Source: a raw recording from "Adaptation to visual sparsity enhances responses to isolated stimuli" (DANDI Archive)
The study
The authors image genetically targeted neurons of the motion-vision pathways in the optic lobe of living, head-fixed Drosophila viewing light and dark patterns. They ask how these neurons adapt to stimulus sparsity, that is, whether contrast changes are rare and isolated or dense. The optic lobe is built of repeating columns serving neighbouring points of the visual field, with ON (brightening) and OFF (darkening) pathways.

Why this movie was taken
It is one of many recordings, across cell types and indicators, made to measure responses to such stimuli; it was not chosen for what it shows. Mi1 neurons (ON-pathway medulla cells) of a 2-7-day-old female (+;+;R19F01_iGluSnFR) express iGluSnFR, brighter when more glutamate reaches the cells. One optical plane. Top: fluorescence. Bottom: difference from each pixel's median in this clip (grey none, white brighter, black dimmer). First minute of 15 min; 156 frames, each averaging 5 raw frames, about 0.38 s apart (assuming 13 frames/s; the file also carries a conflicting rate of 3). Stimulus identity and times are not recorded; scale unknown; orientation may be rotated or mirrored. Images are background-subtracted and smoothed. Speckle is photon noise; paired black and white edges may be tissue motion, faint stripes stray stimulus light. Bleaching is uncorrected.

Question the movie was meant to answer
Does the glutamate signal at Mi1 neurons change during visual stimulation, and if so where, when and in which direction?

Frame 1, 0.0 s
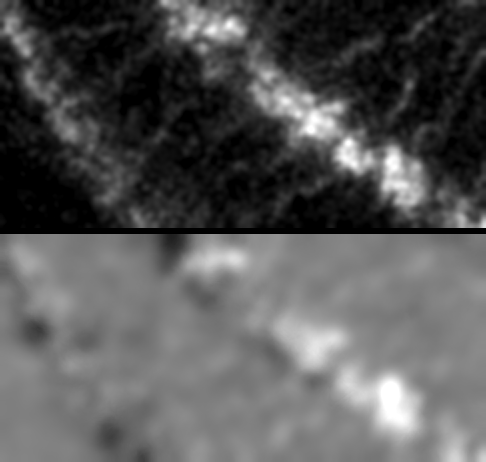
Mi1 is a columnar medulla neuron, roughly one per visual-field point, and a main relay of the ON pathway. From other work, its arbors lie in layers M1, M5 and M9-10, and its main lamina input, L1, is glutamatergic. On Mi1 in M1 and M5, iGluSnFR rises at light-off and falls at light-on, as L1's own signal does; in M9-10 it is weak and rises at both (PMC6845231). Glutamate-gated and GABA-gated chloride channels together turn that input into ON responses (PMC6845231), so brightening probably excites Mi1 partly by relieving inhibition. iGluSnFR on the Mi1 membrane therefore reports input reaching the cell, not its own voltage. The recording asks whether this input changes during visual stimulation, and the wider study asks how it adapts to sparse versus dense contrast.

Here Mi1 arbors form two layers, a bright one broken into column-like clumps and a dimmer one, with thin neurites between them and on the bright layer's far side. That layout would fit M5 with either M9-10 or M1, so the dim layer's identity stays open.

Several bright-layer clumps sit above their clip median, one strongly, while the dim layer is mixed. Glutamate may be locally raised, but dark flanks beside some clumps suggest displacement, and early frames precede bleaching, so one frame cannot establish a response.

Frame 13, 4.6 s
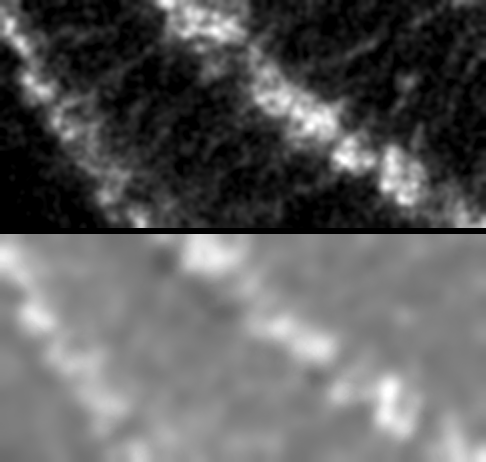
Glutamate reaching the Mi1 arbors probably falls and then rebounds across both layers at the end of this interval. The dim layer sits about 6 to 20% above its clip median from 0.4 to 3.5 s, drops to 14% below it at 3.8 s, stays low at 4.2 s and jumps to 32% above at 4.6 s. The bright layer follows in step with a smaller swing, from a 13% excess at 3.5 s to about 9% and back to 17%. Its standing excess fits a raised early baseline before bleaching as well as ongoing release.

A shared dip and rebound is what L1 should give when a wide area brightens and then darkens again. Tissue movement explains it poorly, because neither layer changes position with the dip. In four other flies of this study, whose recordings of Mi1 also start at the beginning, the signal dips at the same 3.8-4.2 s, which points to a common stimulus. The rise from the first frame to 0.4 s also occurs in those flies; it could be a stimulus onset or the start-up of the recording.

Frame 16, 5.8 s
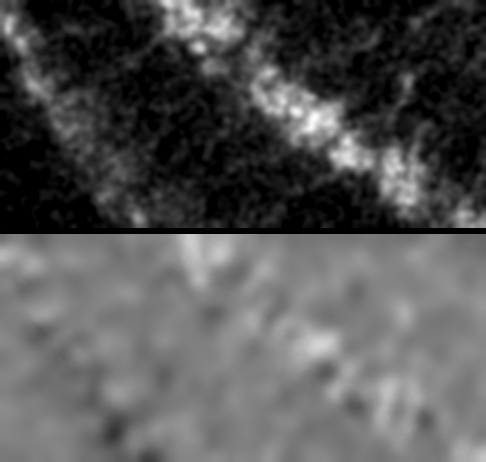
Glutamate reaching the Mi1 arbors probably falls abruptly at the end of this interval, in both layers. From 4.6 to 5.4 s the dim layer stays 22 to 32% above its clip median, and the bright-layer clumps remain raised. By 5.8 s, one averaged frame later, the dim layer has dropped to 7% below median and its clumps have faded, while the bright layer keeps only a weaker, patchy excess of about 7%. Bleaching would not produce so sudden a step, whereas iGluSnFR can follow a real drop this quickly. The fall is uneven: one end of the dim layer stays slightly raised.

The fall resembles the dip at 3.8 s, which strengthens the case for a transient shared across columns. Wide-field brightening could cause it by reducing release from L1, an OFF-type neuron. Movement competes only weakly: dark and light patches sit side by side in both layers, but between 5.4 and 5.8 s the dim layer shifts by only a few percent of its own width, too little to remove so much signal. The stimulus itself is not recorded, so brightening is an inference.

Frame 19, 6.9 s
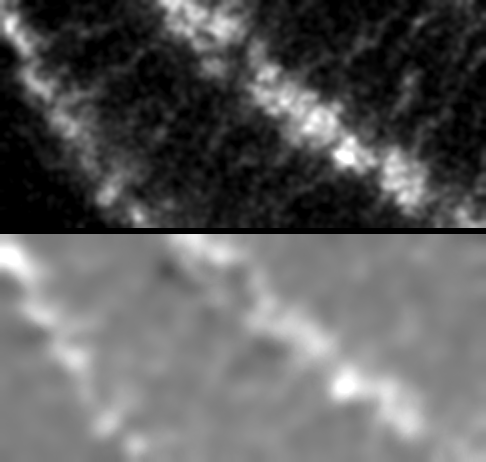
Glutamate reaching the Mi1 arbors probably recovers in both layers after a short trough. The dim layer stays low and sinks further at 6.2 s, mostly at or below its clip median, then brightens in patches at 6.5 s and along most of its length by 6.9 s, in clumps that may be neighbouring columns. The bright layer keeps a patchy excess through the trough and becomes almost continuously raised by 6.9 s, one clump most of all. Bleaching cannot produce a rise.

Renewed release over many columns would explain this: wide-field darkening, or the end of a brightening, should raise output from L1 and, if the dim layer is M9-10, from Mi9. This is the second dip followed by a rebound, which favours a repeated shared input.

Tissue movement may still contribute, because the dim layer also looks narrower and sharper, has dark outer flanks, and the neurites beyond the bright layer have changed. The direction is clear, but a visual cause is not.

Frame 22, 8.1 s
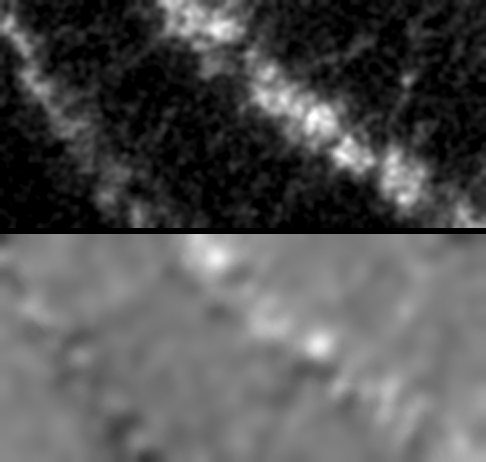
Glutamate reaching the Mi1 arbors probably falls again, for the third time. Both layers stay above their clip median through 7.3 s, the dim one by 22%. By 7.7 s the dim layer has dropped to a mix of weak excess and deficit, and at 8.1 s it is 15% below median, while the bright layer keeps a reduced, patchy excess.

The falls appear at about 3.8, 5.8 and 7.7 s, so they are nearly evenly spaced, roughly 2 s apart if 13 frames/s is right. That favours a shared, paced drive, such as periodic wide-field brightening that repeatedly lowers OFF-type release from L1, over random fluctuation. Four other flies of this study show the same early rhythm of 2.0-2.1 s in Mi1 glutamate, within a frame or two of this one, so a visual stimulus common to the recordings is much more likely than a private rhythm of this animal.

Rhythmic tissue movement would not be expected to match between flies, and the layers' positions do not follow the falls here. A neurite beyond the bright layer lengthens at 7.3 s and shrinks to a spot by 7.7 s, so some movement is present alongside.

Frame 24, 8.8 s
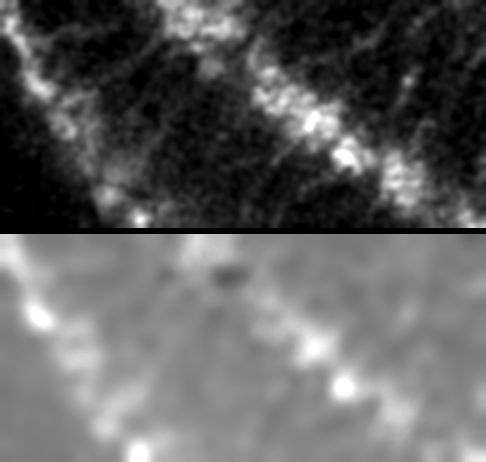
Glutamate reaching the Mi1 arbors probably surges again. The dim layer is still 16% below its clip median at 8.5 s, lower in several clumps, then jumps to 45% above it along its whole length by 8.8 s, its strongest rise so far. The bright layer, patchy at 8.5 s, regains a broad excess of about 16% but gains proportionally less. The dim layer's larger swing does not fit what is known of M9-10, where iGluSnFR on Mi1 responds only weakly and to both light-on and light-off (PMC6845231). One rise per cycle, in step with the bright layer, resembles M1 and M5 under L1 drive, so the dim layer could be M1; its identity remains a guess.

This third rebound follows those at about 4.6 and 6.5-6.9 s, so both falls and rises now recur roughly every 2 s, as repeated wide-field darkening would produce. Displacement explains this rise poorly: the main clumps and the neurite beyond the bright layer stay in place, and the dim layer's gain has few dark flanks. A depth shift cannot be fully excluded, because fine neurites between the layers also sharpen.

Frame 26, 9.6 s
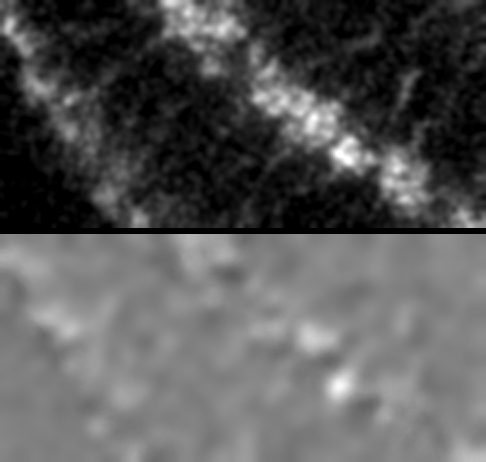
Glutamate reaching the Mi1 arbors probably declines in steps after a rise that took a single averaged frame. The dim layer drops from its 45% peak at 8.8 s to a 21% excess at 9.2 s and about 10% at 9.6 s, still above its clip median. The bright layer is still broadly raised at 9.2 s, but by 9.6 s only two clumps stand out clearly. iGluSnFR usually clears within a few hundred milliseconds or less, so the staged decline probably reflects release tapering after darkening, as an adapting L1 response would. A similar taper followed the rise at 6.9 s before the signal fell below median, so a trough is not yet reached here.

The rise at 8.8 s keeps the roughly 2 s spacing, supporting a paced, shared drive. The neurite beyond the bright layer lengthens now, as glutamate falls, but lengthened at 7.3 s while it was high, so its shifts do not track the signal consistently. Some tissue movement is present, given new dark flanks, but it does not explain the fading along the whole dim layer.

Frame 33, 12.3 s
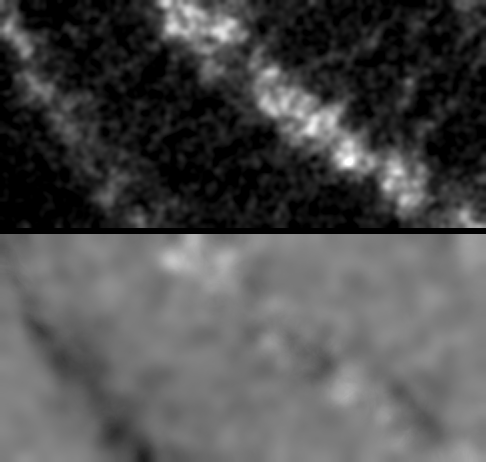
Glutamate reaching the Mi1 arbors probably completes another cycle and falls again. The dim layer sinks to about 20% below its clip median at 10.0-10.4 s. By 10.8 s it is raised 25% along its whole length and the bright layer is broadly raised with it. By 11.5 s only part of the dim layer remains elevated, at 11.9 s it is low again, and by 12.3 s it is 31% below median, its deepest trough so far. That trough is graded along the layer, about 40% below at one end but 14% at the other, so columns are not driven equally.

The rises at about 4.6, 6.5-6.9, 8.8 and 10.8 s strengthen the case for a paced input across columns, such as alternating wide-field darkening and brightening acting through L1. The dark band at 12.3 s follows the dim layer with no matching bright flank, favouring less glutamate over sideways movement. Both layers have slowly shifted since 8.5 s, but this drift is gradual while the signal reverses twice. The bright layer keeps a patchy excess, so its modulation is proportionally smaller.

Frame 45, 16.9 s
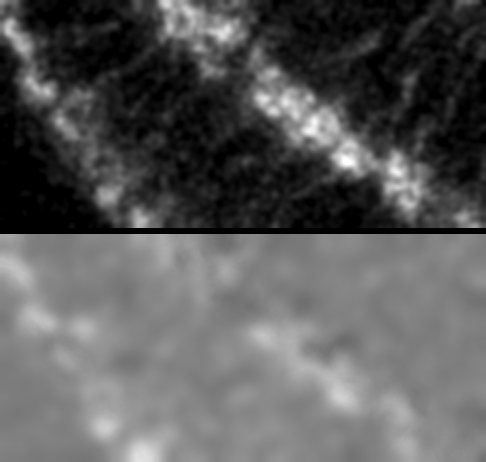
Glutamate reaching the Mi1 arbors keeps cycling about every 2 s. From the 12.3 s trough, the dim layer recovers first at one end, which is 37% above its clip median at 12.7 s while the rest is near median, and is modestly raised throughout by 13.5 s. It falls to 25% below at 14.2 s, rises to 11% above at 15.0 s, falls to about 25% below at 16.2-16.5 s, and jumps to 22% above at 16.9 s. These highs, near 13, 15 and 16.9 s, continue the earlier spacing without a missed beat, as alternating darkening and brightening acting through L1 would produce. The uneven start at 12.7 s suggests that neighbouring columns did not receive the change at the same moment or strength.

The size of the swing has not steadily shrunk over these cycles, so the input shows no clear adaptation at this pace. The bright layer again swings less, in step with the dim one. Its paired light and dark edges at 14.6 s show some sideways movement, but the layers' positions do not oscillate with the signal. Four other flies keep the same rhythm over these seconds, so a shared visual stimulus is the likeliest cause.

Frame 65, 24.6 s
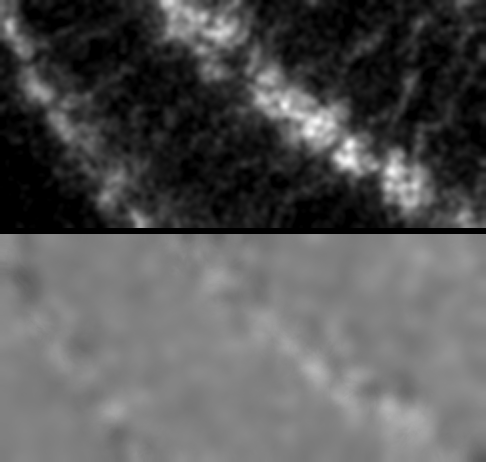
The shared 2 s drive onto the Mi1 arbors stops soon after the 16.9 s high. The dim layer falls to 7% above its clip median at 17.3 s and 7% below at 18.1 s, then stays within about 7% of median through 24.6 s, with only single clumps raised. Its fluctuation drops roughly sixfold compared with the preceding cycles. No surge is hidden between the moments described: no frame in this stretch shows a layer-wide rise or fall like the earlier ones. The bright layer's excess shrinks and turns patchy, returning weakly but broadly by 24.6 s.

Bleaching cannot end a rhythm so abruptly. In the four other flies the rhythm also ends at about 17 s, so a change in the stimulus, probably from full-field changes to a steady or weaker one, explains it better than fatigue of the synapses or loss of synchrony. Steady light would leave L1 release near baseline, as seen here.

Tissue movement is small but present, given the paired edges at 18.1 s. They point in opposite directions in the two layers, so a simple sideways slide cannot explain both; deformation or a depth shift could.

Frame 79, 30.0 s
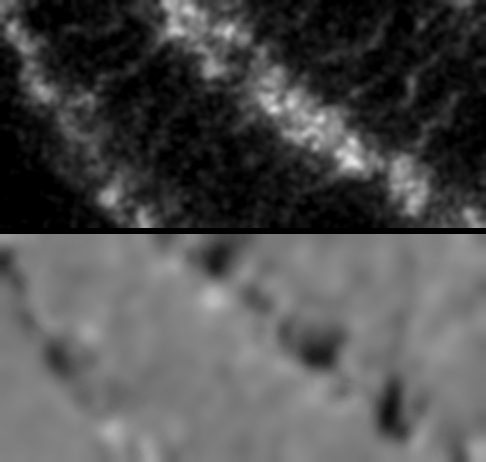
A brief rise in glutamate probably travels along the Mi1 columns, the first such event here. It starts at one end of the dim layer at 27.3 s, where the arbors brighten by about 50% while the other half stays near or below its clip median. At 27.7 s that end has faded and the layer's opposite end is raised about 20%, together with the bright-layer clumps at the first side; at 28.1 s the excess in the bright layer reaches the next clump. Because columns map visual space, an edge or bar moving across the fly's view, darkening one point after another through L1, would fit. Other Mi1 recordings of the study show brief dim-layer surges between 28 and 29 s, two of them travelling in the same order, which supports a visual cause.

The slower change is probably mostly tissue displacement. From 28.1 s deep deficits persist at bright-clump edges, with one clump narrowed, and by 30.0 s the dim layer darkens on its outer side. This lasting deficit is absent in the other flies. The total signal also falls in both layers, so a depth change, lower release or bleaching may add to it.

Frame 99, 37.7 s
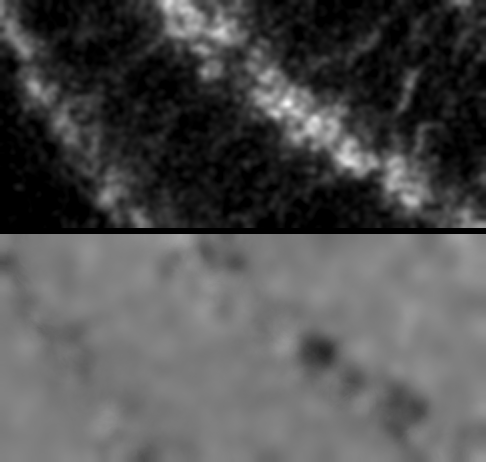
Mi1 arbors receive no clear glutamate surge in these frames, and the main change is probably tissue slowly returning toward its usual position. From 30.0 to 32.7 s the bright layer keeps deep deficits at clump edges, and both layers reach their lowest near 32 s, the dim one 19% and the bright one 13% below its clip median. The bright layer's deficits then weaken unevenly, to about 6% overall at 37.7 s, leaving one compact deficit and a weaker one in the neighbouring end clump. The dim layer recovers less, and is still about 12% below median at 37.7 s although its dark outer edge has softened. Both layers are displaced most near 30-32 s and drift back over the same seconds. Bleaching cannot explain this recovery; a slow glutamate rise could contribute, but deficits hugging edges favour displacement or a depth shift. Four other flies show no such lasting low over these seconds, which also favours something private to this animal.

No frame in this stretch shows the dim layer broadly raised, so the earlier 2 s drive is absent rather than missed between samples. Baseline glutamate release with steady lighting would look like this.

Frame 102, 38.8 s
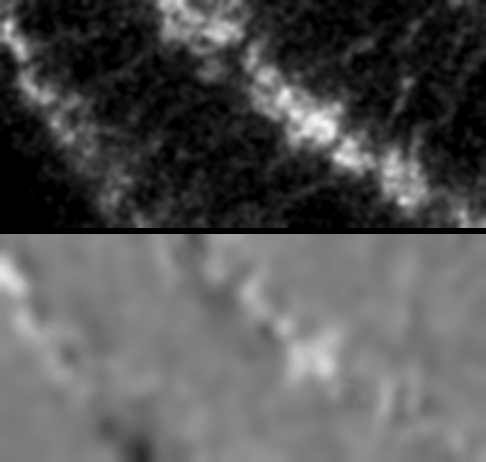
Glutamate reaching the Mi1 arbors probably rises abruptly, column group by column group. Through 38.1 s several bright-layer clumps stay low. At 38.5 s the end clump and the small clump beside it jump above their clip median, to about 13% and 9%, while the middle clump remains low. By 38.8 s the middle clump has reversed from 10% below to 13% above and the first two have lost most of their gain. In the dim layer one end falls to 16% below median at 38.8 s as the opposite end turns slightly positive.

Because columns map visual space, sequential darkening at neighbouring points, acting through L1, could pass along the layer in this way, as a moving edge or bar would do. This order runs opposite to that of the 27.3-28.1 s event.

The tissue also jumps in these frames: both layers and the neurites beyond them shift together by roughly a twentieth of the bright layer's width. That ends the lingering edge deficits and could contribute to some clumps' gain, so the position change and the passing rise are superimposed here. The brief peak followed by loss in the end clump is not explained by a lasting shift.

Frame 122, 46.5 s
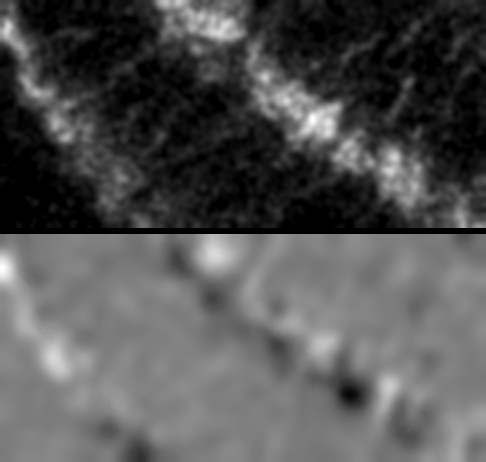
Glutamate reaching the Mi1 arbors probably surges along the rest of the layers at the start of this interval, completing the passage that began in the end clump. At 39.2 s the bright clump at the far side rises 17% and the nearby end of the dim layer recovers to 12% above its clip median. At 39.6 s most of the dim layer jumps to about 40% above median, and by 40.4 s it is back near median. The rise thus crosses the columns in about 1 s, from the bright layer's end clump to the opposite side. At least two other flies of the study show a brief dim-layer surge between 39 and 40 s, with the same order along the layer, so an edge or bar moving across the visual field is the likeliest cause.

Later changes are slower. The dim layer is raised 14-20% at 41.2-42.7 s and sinks to a few percent by 45.4 s, one end falling below median. The bright layer keeps a dark inner edge and brighter outer parts with little change in total signal, which is displacement away from the dim layer. Its small clump dims sharply, by about 20%, in the single frame at 46.5 s, where lower L1 release or movement could act. Four other flies do not clearly share the slow dim-layer rise, so a depth shift may contribute.

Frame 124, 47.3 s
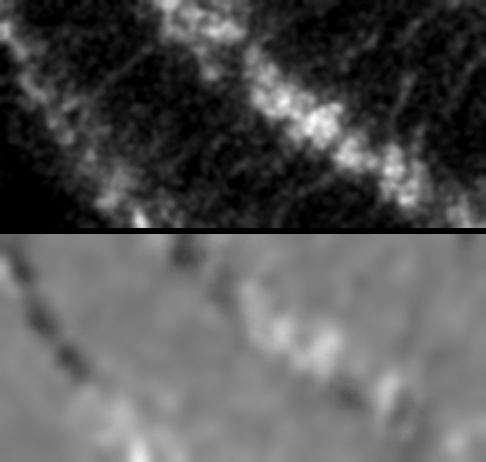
Glutamate reaching the Mi1 arbors probably rises in one group of columns after another. At 46.9 s the bright layer's end clump brightens to 17% above its clip median, while the middle stretch ahead of it and the dim layer's far end are low, the latter by 22%. By 47.3 s the end clump has fallen back, and the middle stretch and the dim layer's far end jump to about 11% and 32% above median. The opposite stretch of the dim layer now falls to about 14% below. So a dip seems to run just ahead of each rise.

As in the passage at 38.5-39.6 s, the order runs from the end clump inward. The slant of the connecting neurites suggests that the middle stretch and the dim layer's far end belong to the same columns, and they rise together here. A feature moving across the visual field, brightening and then darkening each point, would lower and then raise L1 release in this order. The middle stretch gains with little dark flank, favouring glutamate over movement. The small clump's sharp dimming at 46.5 s was brief, largely gone by 46.9 s.

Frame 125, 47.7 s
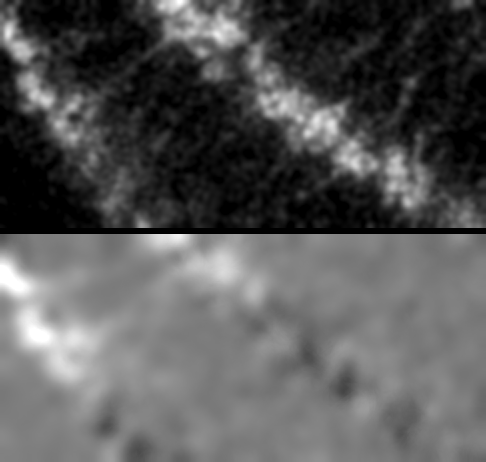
The rise in glutamate probably reaches the opposite group of Mi1 columns, completing a passage along the layer that began in the end clump at 46.9 s. The dim-layer stretch that was below its clip median at 47.3 s is now raised by 35 to 56%, in about three clumps that may be neighbouring columns, and the bright-layer clumps on that side rise to 17% above. Meanwhile the dim layer's far end falls to 6% below median and the bright layer's middle stretch loses its gain.

A slanted neurite runs from the raised part of the dim layer toward the raised bright clumps and is itself slightly brighter, supporting the column pairing I inferred. A feature moving across the visual field and darkening successive points, with release from L1 following, fits this order and its duration of about 0.8 s. Two other flies show surges within about a second of this one, travelling in the same order, which makes a private movement of this animal an unlikely cause.

The tissue does step sideways in this same frame, layers and neurites together, by a small fraction of the bright layer's width. That shift cannot by itself carry a rise from one column group to the next over three frames.

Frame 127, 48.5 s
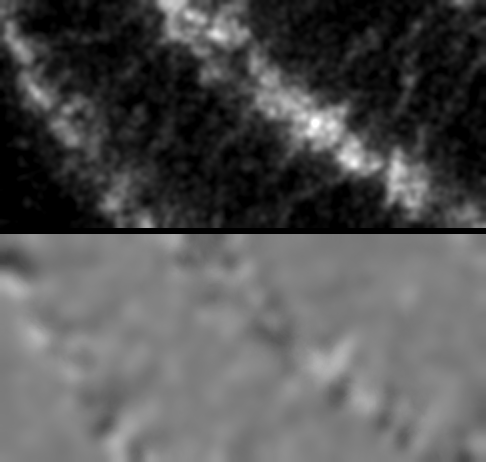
Glutamate reaching the Mi1 columns raised at 47.7 s probably falls back to baseline within one averaged frame. By 48.1 s most of the dim-layer stretch has lost its excess and the bright-layer clumps on the same side are near their clip median, where they roughly stay at 48.5 s. Only the outermost end of the dim layer is still about 18% raised at 48.1 s, and it too is gone at 48.5 s, as if the trailing edge of the rise had left the columns in view. So brief a pulse at each place fits OFF-type release from L1 after local darkening; iGluSnFR can clear this fast.

The opposite columns do not rise in exchange: at 48.1 s the dim layer's far end and the bright middle stretch keep patchy, small deficits, and by 48.5 s only part of that stretch is modestly raised. A passage in one direction would behave like this, whereas a see-saw tilt would not.

The tissue keeps the new position it took at 47.7 s while the signal returns to baseline, so the surge was not simply that step. At 48.1 s the dim layer is brighter on its outer edge and darker on its inner one, which is the mark of the shift.

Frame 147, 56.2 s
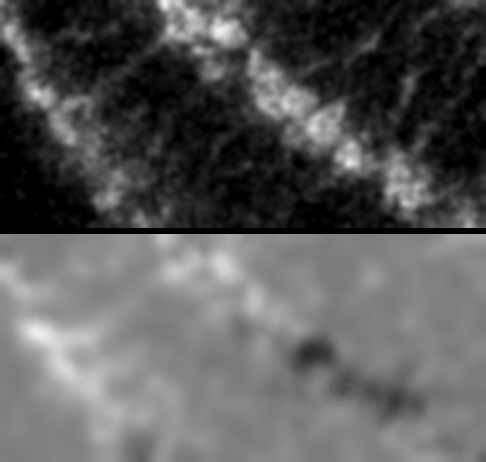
Glutamate reaching the Mi1 columns probably begins another passage along the layer after several seconds of weak change. The dim layer is about 5% above its clip median from 48.8 to 51.2 s and falls to about 7% below from 52.3 to 55.4 s. Two other flies show a larger fall over the same seconds, so a wide-field change in lighting may have lowered L1 release slightly. Slight displacement adds a brighter outer edge and darker inner side to the dim layer.

At 55.8 s one end of the dim layer jumps to 52% above median while the rest is still low. By 56.2 s that end is fading, the middle of the dim layer is raised by more than 40%, the bright-layer clumps on that side and the slanted neurite leading toward them are raised too, and the bright layer from its middle to end clump drops below median. The rise therefore runs from this side toward the far end, the order seen at 27.3 s and the reverse of 46.9-47.7 s. A moving edge or bar darkening successive points, acting through L1, would fit. The middle stretch has also split into sharper clumps, so some tissue movement accompanies it.

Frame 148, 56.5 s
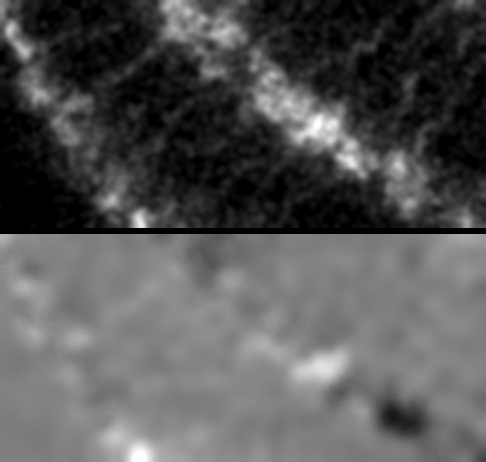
The rise in glutamate probably moves on to the next group of Mi1 columns, one averaged frame after the last. The dim layer loses most of its excess, leaving scattered weak patches, and the bright-layer clumps on the first side fall to around or below their clip median. The dim layer's far end jumps to 28% above median, and the bright layer's middle clump, which was deeply low, becomes strongly raised together with it.

These two sites also rose together at 47.3 s, supporting their pairing as shared columns. The sequence since 55.8 s, from one end of the dim layer through its middle to its far end in about 0.8 s, fits local darkening passing across the visual field, with OFF-type release from L1 following it.

The bright end clump, lying beyond the middle clump and so next in line, stays low, about 16% below median, and its deficit becomes more compact. A dip just ahead of the rise was also seen at 46.9-47.3 s, and would fit brightening before darkening at each point. A see-saw tilt, which should lift the end clump too, fits poorly, although some deformation remains possible.

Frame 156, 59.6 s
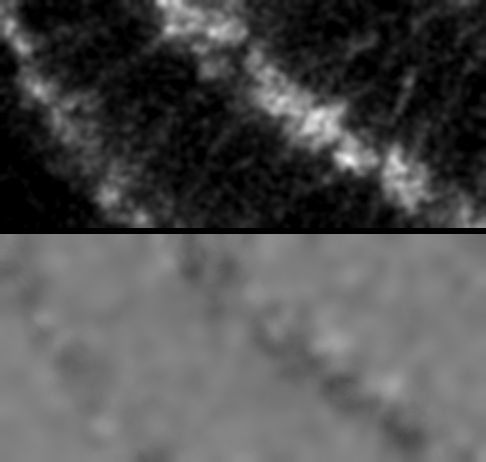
Glutamate reaching the Mi1 columns that surged at 56.5 s probably falls back within one averaged frame, and no comparable surge follows. By 56.9 s the dim layer's far end is near its clip median and the middle clump keeps only a small excess on its inner side. The end clump has meanwhile lost its deep deficit and sits slightly above median. The first group does not rise in exchange, as after 47.7 s, so this looks like a local pulse leaving the columns in view. Two other flies show the same order of rise along the dim layer at about 57 s.

Later changes are weak. The small clump beside the middle clump dims somewhat at 59.2 s and partly recovers by 59.6 s; locally reduced L1 release or movement could cause this. At 59.6 s the bright layer's darker inner and brighter outer edges suggest displacement away from the dim layer.

Over the minute, glutamate at Mi1 rose and fell first broadly, about every 2 s until 17 s, and later in brief waves passing along the columns. Other flies share both the rhythm and the waves, so a visual cause is very likely, though the stimulus itself is not recorded.

